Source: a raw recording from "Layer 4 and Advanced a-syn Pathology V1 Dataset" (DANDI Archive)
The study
Alpha-synuclein preformed fibrils, which seed Lewy-like aggregates, were injected into mouse primary visual cortex (V1), and neuronal calcium was imaged there in vivo: layer 4 at 3-6 months after injection, and another mouse line at an advanced stage.

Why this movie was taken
It is one of many recordings collected to follow V1 activity; it was not chosen for what it shows. Live Scnn1a-Cre:GCaMP8s mouse 1778, 6 months after injection; the file does not say whether it received fibrils or was a control. Two-photon imaging of GCaMP8s, targeted mainly to layer 4 excitatory neurons; it brightens when they fire and does not label aggregates. Visual stimulation run labelled DG (read as drifting gratings); stimulus times are not stored. Left: fluorescence, fixed contrast. Right: same field, dF/F above each pixel's 30th percentile in this clip, 0% (black) to +93% (white); fine speckle is noise, embossed edges are tissue motion. The clip is raw frames 593-1192 of 1500, acquired at 10 Hz, 4 averaged per frame (0.4 s each), 0-59.6 s of clip time. Frames were rigidly aligned and smoothed; averaging blurs fast events. No bleaching correction is stated. Spatial scale unknown; the picture may be rotated or mirrored.

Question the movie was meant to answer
Which parts of the field, if any, change in calcium signal during the run, when, and how are any changes distributed in space and time?

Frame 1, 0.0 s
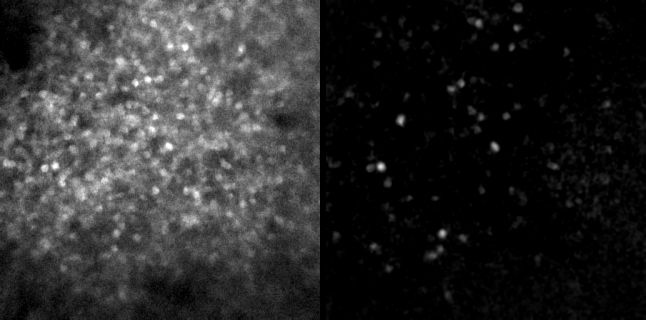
The field is a sheet of primary visual cortex packed with small, round GCaMP8s-expressing cell bodies, mostly layer 4 excitatory neurons, set in a haze of labelled dendrites and axons; the dark gaps are probably blood vessels or their shadows. Layer 4 is a main target of visual thalamic input. When thalamic and local recurrent excitation drive one of these cells to spike, calcium enters through voltage-gated channels, binds GCaMP8s and brightens the soma, then is pumped out over a fraction of a second or more. In mouse V1, neighbouring neurons often prefer different orientations, so a drifting grating would be expected to recruit a scattered subset rather than a patch. The study asks whether seeded alpha-synuclein pathology alters such activity, but this mouse's treatment is unknown and aggregates are invisible here.

At the start the network is sparsely active: a few dozen isolated, soma-sized spots stand above their own baselines, a few strongly, while most neurons and the surrounding neuropil stay near theirs. Active cells are dispersed, with some close pairs and a small group in the lower field. Some may be decaying from earlier firing. Many somata with high resting fluorescence show little dF/F, probably reflecting expression or focus. Whether a grating is on cannot be told.

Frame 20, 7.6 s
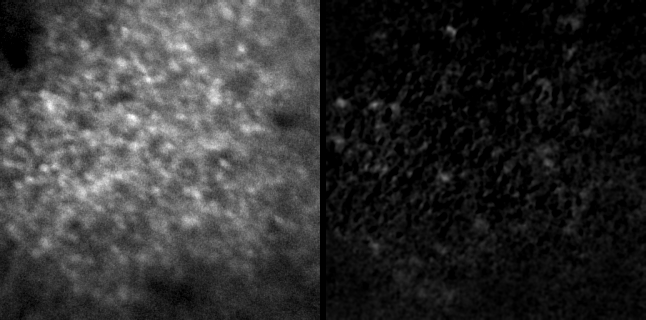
The opening ensemble quietens and then fires again, before activity turns over cell by cell. Most of the first somata have faded by 2.4 s, but more than half of them are raised again at 4.0-4.4 s, at about their starting strength on average. One cell on the left is brightest at 1.2 s and never fully fades; at 4.0 s its immediate neighbour has briefly become equally bright. In mouse V1, GCaMP8s signals usually fall by half in well under a second [PMC10060165], so that cell probably kept firing, and the return of the same set points to repeated shared drive, visual or ongoing. The handover comes next: a central cell peaks at 4.0 s, another at 5.2 s, and a few near the left edge at 6.4 s, without a spreading wave.

The broad signal also dims at 2.4 s and lifts at 4.0 s, together with the ensemble. The somata keep their places and do not blur, so shared neuropil activity explains this better than a focus shift. By 7.6 s the somata are smeared and dF/F is embossed, so tissue motion, probably from the animal moving, hides weak responses: the apparent quiet is not evidence that the neurons are silent.

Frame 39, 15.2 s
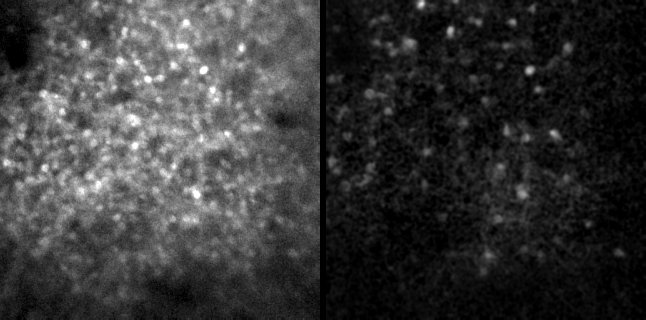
A scattered group of neurons now fires strongly within the same short window, a clearer burst than the earlier cell-by-cell turnover. Once the tissue settles and somata sharpen, only a few cells are raised at 10.0 s. One neuron rises at 10.4 s and is fully bright by 10.8 s, and by 12.8 s about ten somata are strongly active, mostly in the upper and right-central field, with inactive neighbours between them. Shared visual drive onto similarly tuned cells is a plausible cause; a change in arousal after the movement is another.

The cells then diverge. Some have largely faded by 14.0 s, while one that rose with the burst is still bright at 15.2 s, and an upper cell raised since 6.4 s peaks at 12.4-12.8 s. Both probably kept spiking. By 15.2 s a wider, weaker set has joined, including cells lower in the field. The background dips at 14.0 s and recovers as this set joins, so part of the broad rise is probably neuropil activity accompanying the firing.

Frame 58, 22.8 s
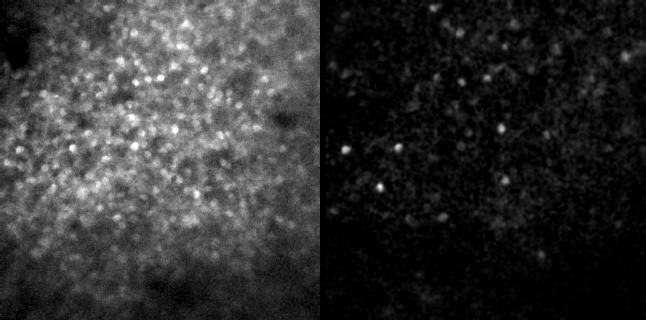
The active ensemble is replaced again: the earlier activity makes a last broad peak, a few upper-field neurons then fire strongly for several seconds, and a different set takes over. At 15.6 s about twenty-five scattered neurons are raised, more than in the first burst; most are weak by 16.4 s. At 17.6 s streaked dF/F suggests tissue motion, yet one upper-central neuron is already rising. By 19.2 s it and a near neighbour are among the strongest responders, while the cell between them, bright at rest, barely changes, so the response belongs to individual neurons rather than the local patch. A third upper neuron weakens by 20.4 s, but the pair stays high and is only faint at 22.8 s; this outlasts one GCaMP8s decay and probably reflects repeated spiking.

The handover at about 22.4 s is sharp. Two neurons on the left, rising since 21.6-22.0 s, and one near the centre are newly bright at 22.8 s, and a left-edge neuron that had flashed at 18.0-19.6 s fires again. Such a handover would fit a change of grating direction, but spontaneous activity could do the same. The background lifts from 19.2 s, peaks near 20.8 s and then falls, probably shared neuropil activity.

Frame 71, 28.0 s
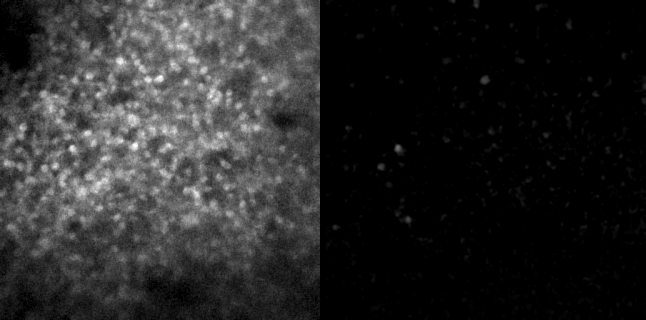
One neuron now dominates while the rest of the ensemble dies away. Of the left-hand cells lit at 22.8 s, the one at the edge is weak by 23.6 s, and the lower one holds until about 25.2 s before fading, as does the central cell more gradually. The third instead climbs further, stays very bright from 23.6 to 26.0 s, then declines to a faint signal by 28.0 s. Because this outlasts a single GCaMP8s decay, the cell probably fired a sustained train, with calcium clearing as firing slowed. Cells that overlapped therefore stopped separately, which fits differences in tuning or adaptation, or spontaneous firing.

Near the right edge, one neuron weakly raised since 22.4 s strengthens from 24.0 s with two others; it peaks at 24.8 s and is still partly raised at 26.4 s. Motion streaks at 24.4 s obscure fainter responses. At 25.2 s a diffuse lift covers the upper and right field but not the lower left, as regional neuropil activity would. By 28.0 s only weak, scattered somata remain. The broad signal drops at 26.4 and 28.0 s, with a partial rebound between, while the somata stay sharp and in place; a lull in neuropil activity is likelier than a focus shift, though it could hide weak rises.

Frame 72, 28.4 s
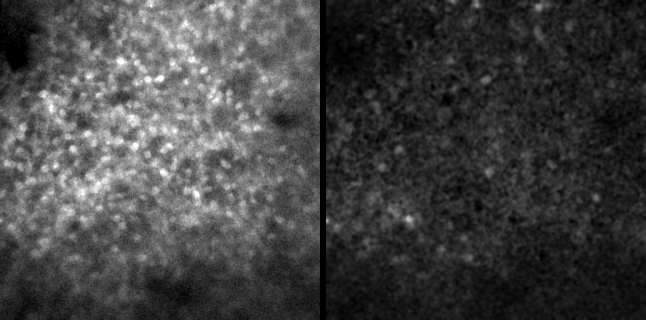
The broad signal returns within one 0.4 s step, while individual neurons move in different directions beneath it. Fluorescence rises by about a fifth across the labelled tissue, in every part of the field at once, and far less in the dark upper-left corner. The somata keep their positions and sharpness, and their contrast against the background rises only about half as much as the background itself. Synchronous activity in dendrites and axons, in or just outside the focal plane, fits this better than a focus shift or a uniform change in signal level. In V1 of other mice, neuropil fluctuations are highly coherent over at least 200 µm [PMC5519560].

The left-hand neuron that fired the long train weakens further despite the lift, so its calcium is probably still clearing. In contrast, a neuron below it brightens to become one of the strongest, and a central cell and one at the upper edge now stand out. These may have just spiked, but one averaged frame cannot separate weak firing from the shared rise. No wave or patch of activation appears.

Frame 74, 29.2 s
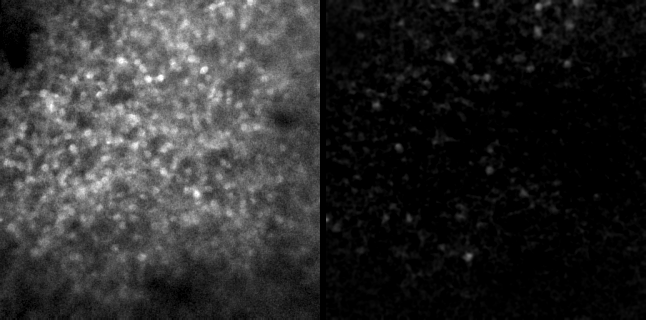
The broad signal decays over 0.8 s, while a few neurons hold or increase their calcium against it. By 29.2 s most tissue sits at or below its dF/F floor, with the upper field less affected. Having jumped in one step, the signal falls in progressively smaller ones, and the somata stay in place with only slight motion. That fast-rise, slower-fall course is what a brief synchronous volley in the neuropil would produce as its calcium clears; a focus shift or signal-level change has no reason to follow it. The dim background can still hide weak firing, so apparent silence in the lower and right-hand field is not proof that those cells stopped.

The lower-left neuron that led at 28.4 s loses most of its signal, probably a brief spike response now clearing. Another neuron lower in the field brightens at 28.8 s and remains the clearest there at 29.2 s. Several upper-field somata also stand out despite the dimming, so they probably spiked recently. One left-hand cell persists while its close neighbour fades, again showing cell-by-cell activity rather than a spreading patch.

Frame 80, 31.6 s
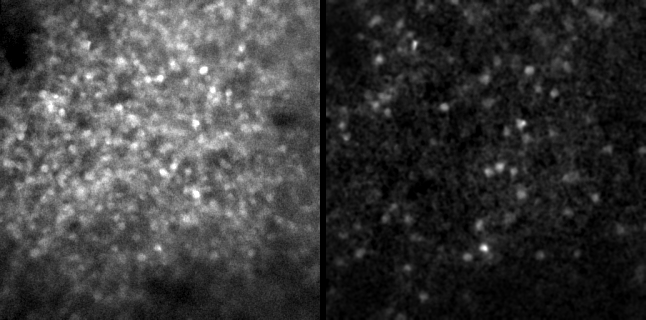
A widely scattered ensemble of neurons fires within about a second, the broadest recruitment since about 15.6 s. The field is nearly blank at 29.6 s, then its shared signal recovers by 30.4 s with few distinct somata. At 30.8 s several upper-left neurons are already raised, although motion streaks blur the tissue. By 31.2 s about twenty somata stand out from upper left to lower field, some fifteen of them new in that one step, including a central-right trio and a cell above it. Most hold or climb at 31.6 s, so calcium is still entering at least as fast as it is cleared.

The strongest responder is a lower neuron beside the one that led at 29.2 s, which is now only modestly raised. Such soma-by-soma rises, with quiet neighbours between, point to spiking rather than the shared background swing, though the blur at 30.8 s probably makes the onset look more abrupt than it was. Several members had also been active around 15.6 s, so part of that earlier ensemble has returned. A new grating, or arousal accompanying the movement, could supply the common drive.

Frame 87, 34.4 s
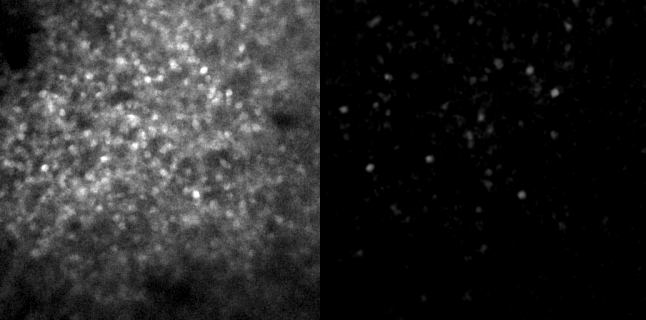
The ensemble disperses over about two seconds, each neuron on its own time course, while a few cells keep firing and new ones join. The cell above the central-right trio fades first, within about 0.4 s, as expected when calcium clears after a brief spike burst. The trio and the strongest lower neuron decline more gradually. In contrast, the neuron just below the trio climbs until about 33.6 s and remains clear at 34.4 s, as do two upper-right cells. Holding calcium up for over two seconds suggests repeated spiking, perhaps to a continuing stimulus.

A left-edge neuron switches on at 32.0 s and peaks near 33.2 s, another left-hand neuron switches on at 32.8 s and peaks around 33.2-33.6 s, and a more central one appears at 33.6 s. Their staggered onsets argue against one common pulse driving everything.

The shared signal then falls at 34.0 s, most in the lower field, and further at 34.4 s. The somata remain sharp, so this is probably a regional fall in neuropil activity; it lowers the baseline beneath weak cells, and the surviving somata are the reliable responses.

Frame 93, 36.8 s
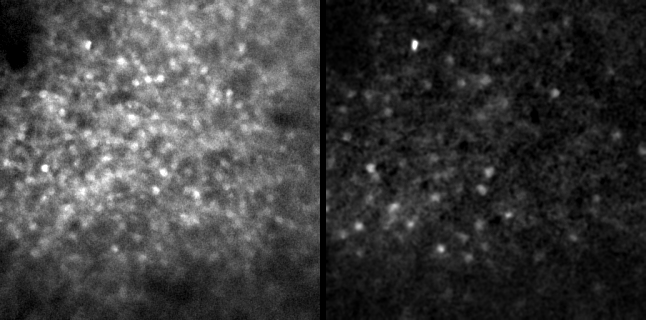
The network hands over again: most survivors of the last ensemble go quiet, a few neurons keep firing, and a new set builds, mainly in the lower field. By 34.8 s the lower-right and central-left somata have largely faded. One upper-right neuron instead stays bright until 36.4 s and weakens only at 36.8 s, far outlasting a single GCaMP8s decay, so it probably kept spiking. A left-hand cell fades at 34.8 s but is raised again from 35.6 s, as with a second bout of firing.

An upper-left neuron that had joined the ensemble at 30.8-33.2 s and then gone quiet fires again at 36.0 s, nearly doubles its signal by 36.4 s and becomes the strongest responder. Sustained accumulation suggests a spike train rather than one brief burst. A lower neuron is clear by 36.4 s, and several lower-left somata and a central pair stand out by 36.8 s.

The shared signal recovers gradually this time, most in the lower left where the new set lies, as neuropil activity accompanying local firing would. Slight softening at 36.8 s means the weakest lower-field rises are less certain.

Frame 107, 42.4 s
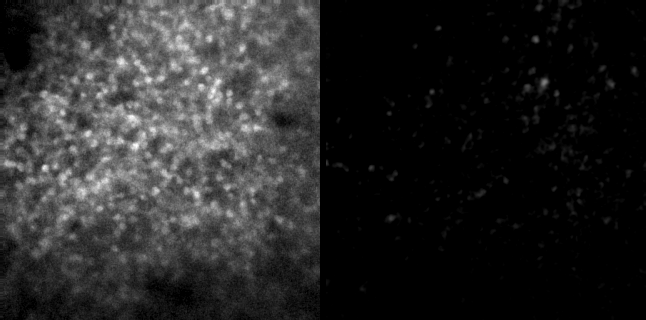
The network recruits another scattered ensemble, which then dissolves as most neurons clear their calcium. The lower neurons and central pair that had joined by 36.8 s weaken by 37.6 s, while the upper-left neuron stays bright until 38.8 s and is nearly gone by 40.4 s, consistent with a spike train that ended.

By 38.8 s many separate somata are raised. The left-hand cell, which had dipped at 37.6 s, rebounds to become the strongest responder, so it probably fired a fresh burst rather than one continuous train. It remains high at 40.4 s, then fades. A lower-central neuron becomes bright only at 39.6 s and is lost by 41.6 s, so recruitment is staggered. Motion streaks at 38.8 and 40.4 s make the weaker responses uncertain.

A small upper-right group outlasts the rest, from 40.4 s into 42.4 s, possibly through local or shared drive. The shared signal then drops again, more on the left and below, so the near-blank field does not show that the neurons are silent.

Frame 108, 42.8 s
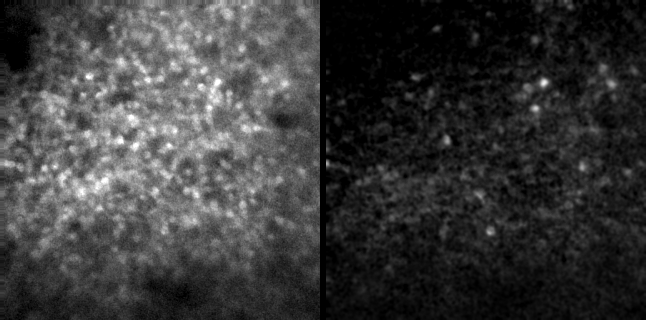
A few scattered neurons fire anew within a single 0.4 s step, while the upper-right group stays active. Its leading cell brightens further, and a neuron just below it goes from barely detectable to nearly as strong, whereas the leader's dimmer neighbour on the left changes much less. Single somata also appear near the centre, toward the right and in the lower field, with quiet cells between them. Each rises well above its surroundings, so calcium entry during recent spiking is the likeliest cause. The spread fits sparse drive onto selected cells, visual or spontaneous, rather than activity spreading out from the upper-right group.

The shared signal also returns, mainly across the middle, lower and right-hand tissue, while the upper left stays near its floor. The somata do not lose contrast, so a burst of neuropil activity that spares the upper left is a better explanation than defocus. It still makes the weaker rises uncertain, and one step cannot show whether the new cells will keep firing.

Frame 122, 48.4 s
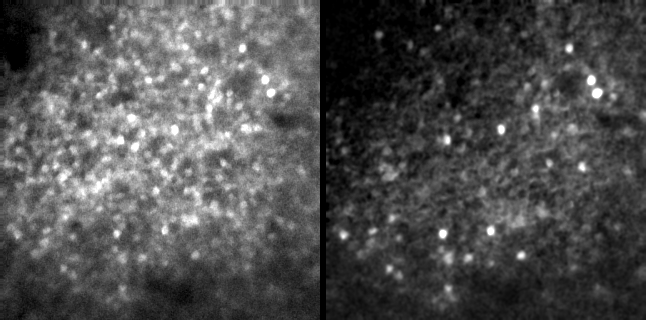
The network builds towards the clip's strongest activity so far, partly by re-recruiting neurons. After a shared-signal drop at 43.2 s, some twenty neurons are up at 44.8 s, with a broad lift in the lower and right-hand field. They include a central-right cell, almost gone by 45.6 s as after a brief burst, and a lower-left group that stays more weakly raised.

From 46.4 s another set strengthens while the background is only moderate. By 47.6 s two adjacent neurons near the right edge fire intensely, and both are still very bright at 48.4 s, so spiking probably continued. A central neuron joins by 47.6 s, and two lower ones by 48.4 s; the right-hand pair and this central neuron had also been raised at about 24-25 s. Three cells active at 42.8 s (left-central, right and lower) fire again after a lull, and the one beneath the former leader has stayed raised throughout, while the leader itself is weak. This partial repeat could reflect a returning preferred stimulus or a recurring spontaneous ensemble.

The broad lift at 48.4 s, the largest in the clip so far, includes a diffuse lower patch and spares the upper left. It accompanies the somatic firing and is probably neuropil activity.

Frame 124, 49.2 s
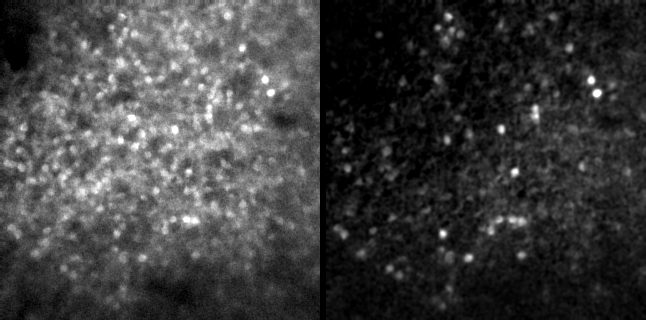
The ensemble reaches the clip's broadest recruitment so far at 48.8 s, about forty scattered neurons, and within it neighbouring cells fire together. A short row of four or five adjacent lower-central somata brightens almost together within one 0.4 s step at 48.8 s and dims only partly by 49.2 s, slower than a single GCaMP8s decay, so some spiking probably continued. Unlike the usual scattered recruitment, this fits shared local or thalamic input. The row appears at the edge of the diffuse patch seen at 48.4 s, which may have been local neuropil activity leading into the cells' firing. A small cluster at the upper edge also appears at 48.8 s. The other somata stay as sharp as before, so a focus shift is an unlikely cause.

Elsewhere the ensemble starts to turn over. The intense right-hand pair stays high, probably still spiking, while the upper-right neuron and the left-central cell decline by 49.2 s. A single neuron between the centre and the row switches on at 48.8 s and persists, and the cell just beneath an already active central-right neuron joins it. The shared signal falls by 49.2 s, exaggerating the weaker declines.

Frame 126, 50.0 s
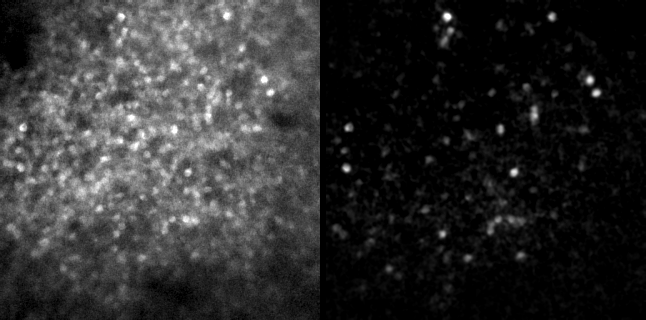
The ensemble shifts to a few neurons at the upper and left edges, while cells recruited earlier clear their calcium. One soma in the upper-edge cluster strengthens at 49.6 s and is among the brightest at 50.0 s, but its neighbours do not follow, so it is spiking on its own drive. A second upper-edge neuron, farther right, also rises. Two left-edge neurons climb over both steps, the lower leading, and gain brightness even as the surrounding tissue dims, so spikes are probably still adding calcium.

The central neuron and the lower-central row weaken by 49.6 s, while the shared signal is steady, so these are probably real declines. The row remains faintly visible at 50.0 s, about a second after it lit, consistent with a little continued firing. The right-hand pair and the neuron above the row remain clear. The shared signal then drops sharply, especially to the right and below, as somata there fade; the somata that remain are still sharp, so the broad fall is probably neuropil activity ending with the ensemble, though it exaggerates the later fading.

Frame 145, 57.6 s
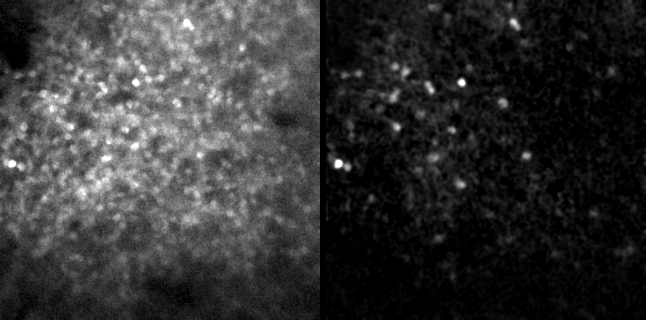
The network hands over to a smaller, left-weighted ensemble that lasts unusually long. The lower-central row is gone by 50.8 s and the right-hand pair, halved by then, lingers to about 52.4 s. One upper-edge neuron clears slowly, while the second fades and then fires again at 51.6 s. The shared signal reaches low points at 50.8 and 54.4 s, with rebounds between, and exaggerates these falls.

Of the two left-edge neurons, the lower intensifies by 52.4 s, and its outer neighbour joins at 53.2-53.6 s. Both stay very bright to 56.4 s; by 57.6 s the first is fading while the neighbour remains intense. Adjacent cells that start and weaken at different times imply separate spike trains rather than one spreading signal.

An upper-left spot, probably two touching somata, is raised from 51.6 s, and a cell nearby fires strongly from 52.8 s; both dip around the 54.4 s low point and recover, far outlasting one GCaMP8s decay. An upper-edge group strengthens more gradually, and several weaker upper-left somata join by 56.4-57.6 s. A persistent grating could sustain this, as could recurrent or spontaneous drive. At 57.6 s the diffuse signal is also highest at upper left and low on the right, so neuropil and somata share the left-sided bias.

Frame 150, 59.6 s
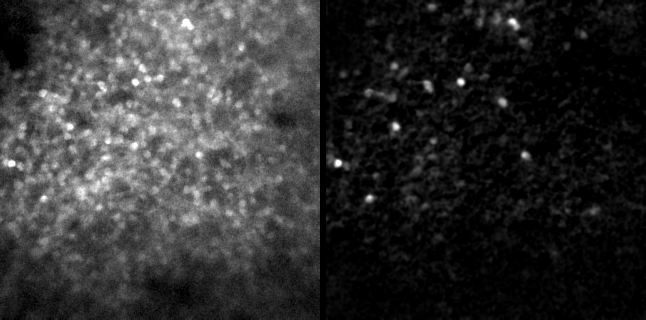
The left-weighted ensemble persists at its core while its weaker members drop out and one neuron rejoins. The outer left-edge neuron, bright since about 53.6 s, is hardly diminished at 59.6 s, and the strong upper-left cell, active for most of that time, dips at 58.4 s and largely recovers. Six seconds far outlasts one GCaMP8s decay, so they probably kept spiking. A lower-central soma fades by 58.4 s and stays dark when the background partly recovers, so its calcium has probably cleared.

Below the left-edge pair, a neuron weakly active at 55.6-57.2 s becomes clear at 59.2 s and strong at 59.6 s. A mid-left neuron strengthens over the same steps, and a central-right one, dim at 58.4 s, rebounds, suggesting renewed spiking. The near-blank field at 58.4 s spares the strongest somata, fitting a lull in shared neuropil activity beneath cells that go on firing. Streaks at 59.6 s make weak rises uncertain.

The clip thus ends as it ran: scattered neurons on separate time courses, without a travelling wave. Without stimulus times or treatment, visual drive and pathology cannot be assigned.

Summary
Layer 4 excitatory neurons in V1 turn thalamic and recurrent input into spikes; calcium then enters the soma, brightens GCaMP8s and is cleared. Throughout this clip, small, scattered sets of neurons fire and replace one another, each cell on its own time course. The opening set fades by 2.4 s, returns at 4.0-4.4 s and is then replaced. Broader ensembles appear around 12.4-12.8 s, 15.6 s, 31.2-32.8 s, 38.8-39.2 s and 44.8 s; the largest, about forty neurons, comes at 48.8 s. A sharp handover occurs near 22.4 s. Some somata brighten briefly, as after a short burst. Others stay bright for seconds, probably through repeated spiking: one left-hand cell from about 22 to 26 s, and an outer left-edge cell and an upper-left cell from about 53 to 59.6 s. A row of adjacent lower-central cells rises together at 48.8 s, a local exception. The diffuse signal also swings by up to about a fifth, often within 0.4 s, across the whole field at once. Somata keep their place and sharpness through these swings, and the signal tends to be high when more somata are active, so they are probably mainly shared neuropil or out-of-focus calcium activity. A small signal-level contribution cannot be excluded.

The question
The movie answers this partly. Calcium changes clearly in individual somata dispersed across the labelled tissue, with inactive neighbours between them; among the responsive cells, near neighbours were no more alike in time course than distant ones. Active sets differ between 0.0, 34.4, 48.4 and 59.6 s; the strongest responses include the right-hand pair at 47.6-50.0 s. The distribution shifts, from widespread at 48.8 s to left- and upper-weighted by 57.6-59.6 s. The diffuse signal changes in all quarters of the field together at 0.4 s resolution, with regional biases such as the sparing of the upper left at 42.8 and 48.4 s; no travelling wave is seen. Motion and low background hide weak responses. Without stimulus times, visual drive cannot be separated from spontaneous activity or arousal; without treatment, no effect of pathology can be inferred.

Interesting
1. Some neurons are re-recruited. The opening set returns at 4.0-4.4 s; cells active at 15.2-16.4 s recur at 31.2-34 s, and those at 40.8-43.2 s at 47.2-49.6 s, more than expected if each cell's activity were shifted randomly in time. This could reflect repeated preferred stimuli or recurring spontaneous ensembles; in V1 of other mice, ensembles occur in both evoked and spontaneous activity [PMC8376248]. Recurrence is fairly certain, its cause unknown. Test: compare stimulus-aligned traces with grey-screen activity and shuffled data.

2. Some neurons stay active for about six seconds, while adjacent left-edge cells start and weaken separately. In V1 of other mice, GCaMP8s typically falls by half in about 0.14 s after a grating ends [PMC10060165], so sustained, cell-specific drive is likely; altered excitability or calcium clearance is less likely. Persistence is clear; mechanism is a guess. Test: targeted electrophysiology with simultaneous imaging, comparing fibril and control mice.

3. The diffuse signal jumps and decays as one, as at 28.0-29.2 s. Similar swings occur in another run from this mouse and in a spontaneous run from a different mouse, so they need not be driven by gratings; elsewhere, V1 neuropil is coherent over at least 200 µm [PMC5519560]. Confidence in a neuronal origin is moderate. Test: image a calcium-independent reference marker together with pupil and running.

